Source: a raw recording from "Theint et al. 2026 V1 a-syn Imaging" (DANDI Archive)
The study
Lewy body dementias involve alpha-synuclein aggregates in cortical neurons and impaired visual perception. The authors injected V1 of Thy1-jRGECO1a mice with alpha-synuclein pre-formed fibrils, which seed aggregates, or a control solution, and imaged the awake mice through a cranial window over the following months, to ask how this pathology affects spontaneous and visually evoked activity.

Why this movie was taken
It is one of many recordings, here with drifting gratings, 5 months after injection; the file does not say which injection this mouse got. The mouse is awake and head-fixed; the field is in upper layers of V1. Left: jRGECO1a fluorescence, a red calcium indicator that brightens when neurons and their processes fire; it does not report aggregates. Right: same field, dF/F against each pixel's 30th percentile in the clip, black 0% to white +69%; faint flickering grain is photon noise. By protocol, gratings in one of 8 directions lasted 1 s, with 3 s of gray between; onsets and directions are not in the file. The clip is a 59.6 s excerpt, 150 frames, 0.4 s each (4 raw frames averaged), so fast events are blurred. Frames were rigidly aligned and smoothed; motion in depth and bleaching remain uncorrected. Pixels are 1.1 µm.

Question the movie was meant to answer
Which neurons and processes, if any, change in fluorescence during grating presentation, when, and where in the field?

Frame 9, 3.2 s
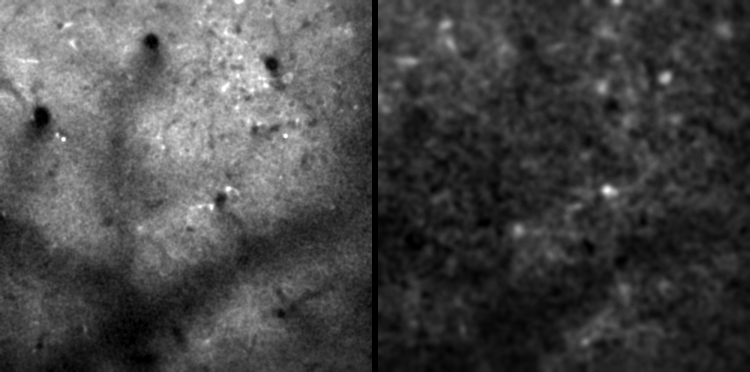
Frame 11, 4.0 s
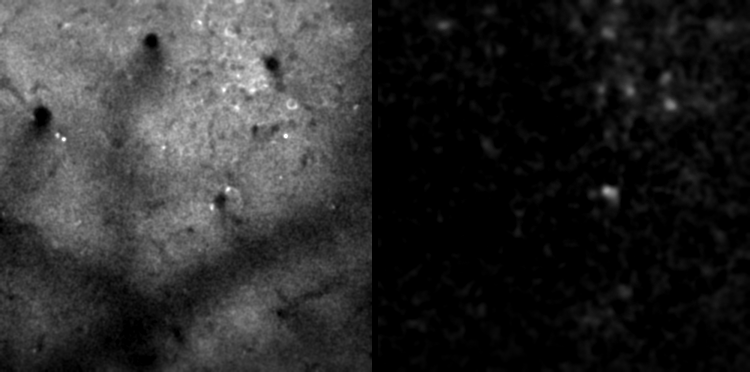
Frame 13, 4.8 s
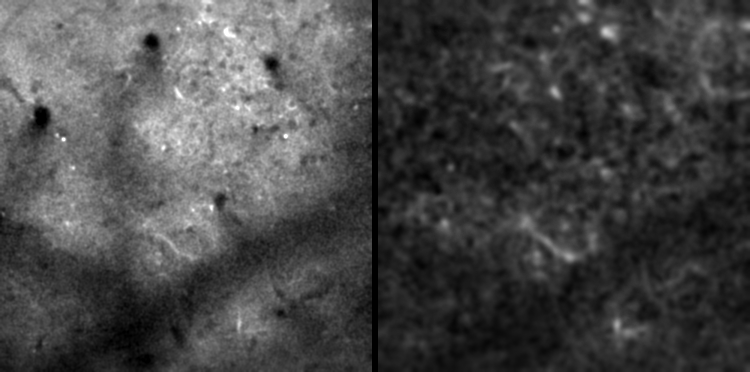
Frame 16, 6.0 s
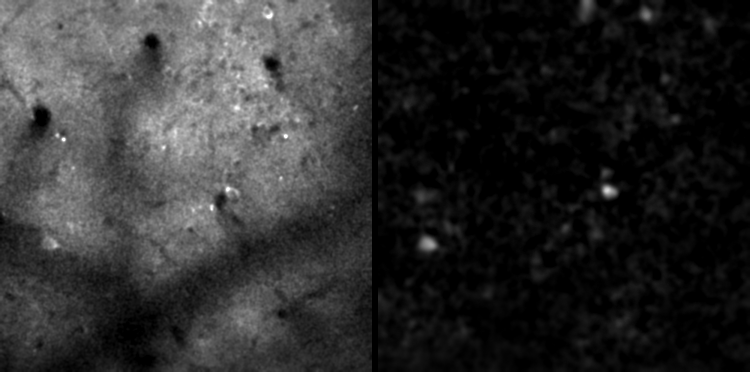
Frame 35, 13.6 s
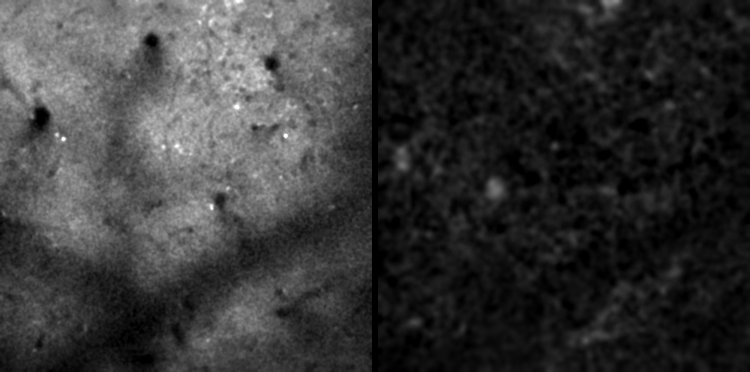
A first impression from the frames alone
A focus joins the between-grating rises and stays dark in the grating-locked ones. Seen: a focus at the same position is clear at 3.2, 23.2, 34.8-35.6 and 59.6 s, which covers four of the six off-cycle neuropil rises. It is only faint at 20.4, 32.0 and 42.4 s. It is not evident in sampled locked windows such as 0.8, 16.8, 25.2, 28.8 and 45.6 s; at 4.8 and 37.2 s nearby processes could hide it. At 22.4 s it appeared before the broad rise. Inference: this is the mirror image of the hooked process and suggests that off-cycle rises recruit a different ensemble, perhaps linked to arousal or movement or suppressed by gratings. A cell entering focus with small movements is the main alternative.

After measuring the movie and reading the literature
One V1 cell active only between grating responses
In an awake mouse watching moving stripes, one small cell or process in visual cortex flared nine or ten times in a minute, never starting within the regular stimulus-paced responses, but with so few flares and so many cells to choose from this may be chance in an ordinary cell that does not respond to the stripes.

What speaks against the claim comes first. The decisive tests, averaging over known stimulus times and comparison with running or pupil, cannot be run: none of these is in the files. The spot's exclusivity rests on 0 of 9-10 flare onsets within 15 stimulus-paced windows, and moving or widening the window by one 0.4 s frame lets in one or two. Because four raw frames were averaged, a one-frame error in onset is possible.

The spot itself is real. It sits at one fixed position, about 5-8 px across, flares up to 63% above baseline after local neuropil subtraction, and clearly exceeds 267 neighbouring control positions. It looks like a small soma or upright dendrite; which is unresolved. Specks lose a little contrast when it flares, but this follows field brightening: with that removed, specks and vessels show no consistent relation to it.

The field has a 4.0 s clock, matching the stated grating cycle. The spot joins 5 of 7 automatically detected off-cycle rises (circular-shift p=0.013, uncorrected for 86 spots), and misses a further hand-listed one at frames 20-22. It also flares at 42.0 and 46.0 s as the field falls just after stimulus-paced responses, which the first reader did not list, and one flare was still decaying through a window. So "no onset in locked windows" holds as first drawn, while "joins the off-cycle rises" is partial.

Is it special? Among 14 comparably active spots, 0.6 with no onset in a window are expected by chance and one was found. Allowing for its selection from 86, p is 0.047 with hand-listed rises and 0.27 with automatic ones. The other four movies give no excess, and the cell itself is not in the same mouse's other fields.

The first reader inferred a different ensemble. Patterns of the two kinds of rise differ by label permutation here (p=0.003) and in 2 of 3 other grating movies, but a stricter circular-shift test here gives p=0.09, or 0.16 without this spot. That remains open. Suppression is also open: the drop in the windows disappears with other neuropil corrections.

Such behaviour is ordinary. About half of superficial layer 2/3 neurons do not respond to gratings (PMC7092962), and "offsemble" neurons inactive during gratings are described (PMC11015011). No link to alpha-synuclein can be tested, and the source preprint could not be opened. My reading: a real, sparse cell not driven by the gratings; suppression possible, unproven.

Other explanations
1. Active suppression by gratings (offsemble-like), about 15%. For: 0 of 15 windows show an entry rise above 2 z; a decaying event keeps falling in frames 93-95. Against: the drop vanishes with other neuropil corrections (-0.14, +0.03 z); chance explains the zero count; low mean in locked frames has circular p=0.087. Needs direction labels.

2. Cell timed to the end of, or about 2 s after, the locked response, about 10%. For: all 7 automatic off-cycle peaks sit at cycle positions 8-0, and onsets at 106 and 116 follow locked windows. Against: only 5 of 14 half-cycles show a field rise above 3%; onsets also at positions 2 and 7.

3. A separate arousal- or movement-recruited ensemble, about 5%. For: locked and off-cycle patterns differ by label permutation (p=0.0003 hand-listed, 0.003 automatic). Against: circular shift gives p=0.09, and 0.16 without this focus. No running or pupil data, so the key test cannot be run.

4. Motion or focus artefact, under 2%. Against: fixed position, shifts up to 0.2 px, partial correlations of specks and vessels within -0.20 to +0.16.

5. Noise, under 1%.

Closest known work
Nearest: PMC11015011 (passages opened), Stimulus encoding by specific inactivation of cortical neurons: awake mouse V1 layer 2/3, drifting gratings; each ensemble has inactivated "offsemble" neurons (roughly a fifth to a quarter of cells) that also have transients spontaneously and between stimuli, and decay faster during their inactivating orientation. Same: active between stimuli, silent in responses. Different: known orientations and many repeats there; here one focus, 15 unlabelled cycles. Nothing of substance is left as new.

PMC7092962 (passages opened): about 50% of superficial layer 2/3 neurons respond to gratings, so an unresponsive cell is unsurprising. No off-cycle firing test in the passages read.

PMC8376248 (passages opened): spontaneous and evoked ensembles in awake mouse visual cortex over weeks; this gap timing is not in the passages read.

PMC13503742 (passages opened): movement and stimulus representations in deep V1 are partly separable, by electrophysiology; different layer and method.

PMC5030095 (passages opened): excitatory cells differ in locomotion response under darkness, gray and gratings; no behaviour is available here.

PMC5519560 (passages opened): V1 neuropil is driven by gratings and fluctuates coherently across the field, as the field-wide rises do here.

PMC8643497 (found, not opened): cortical circuit dysfunction in an alpha-synuclein model; no match in the opening shown.

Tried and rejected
Depth or lateral motion: not supported. A first speck/vessel check used coordinates shifted 20 px by the sheet caption and was discarded; corrected in a check. Focus leading the field: no clear lead. Uniform additive light as sole cause of locked rises: not supported, the rise scales with local brightness. Widespread population of such cells: no excess over chance in any movie. Half-cycle response in every cycle: rejected, 5 of 14 above 3%. Separate ensemble: significant by label permutation, not by circular shift. Low signal in locked frames: circular p=0.087.

Processing of the clip: averaging 4 raw frames gives 0.4 s bins, so an onset may be misplaced by one frame, and one frame is enough to remove the effect. The 59.6 s excerpt supplies only 9-10 onsets and cuts off the last event at frame 150. Alignment, smoothing and the percentile baseline cannot create a fixed, round, repeated flare; the left panel was used for all traces.

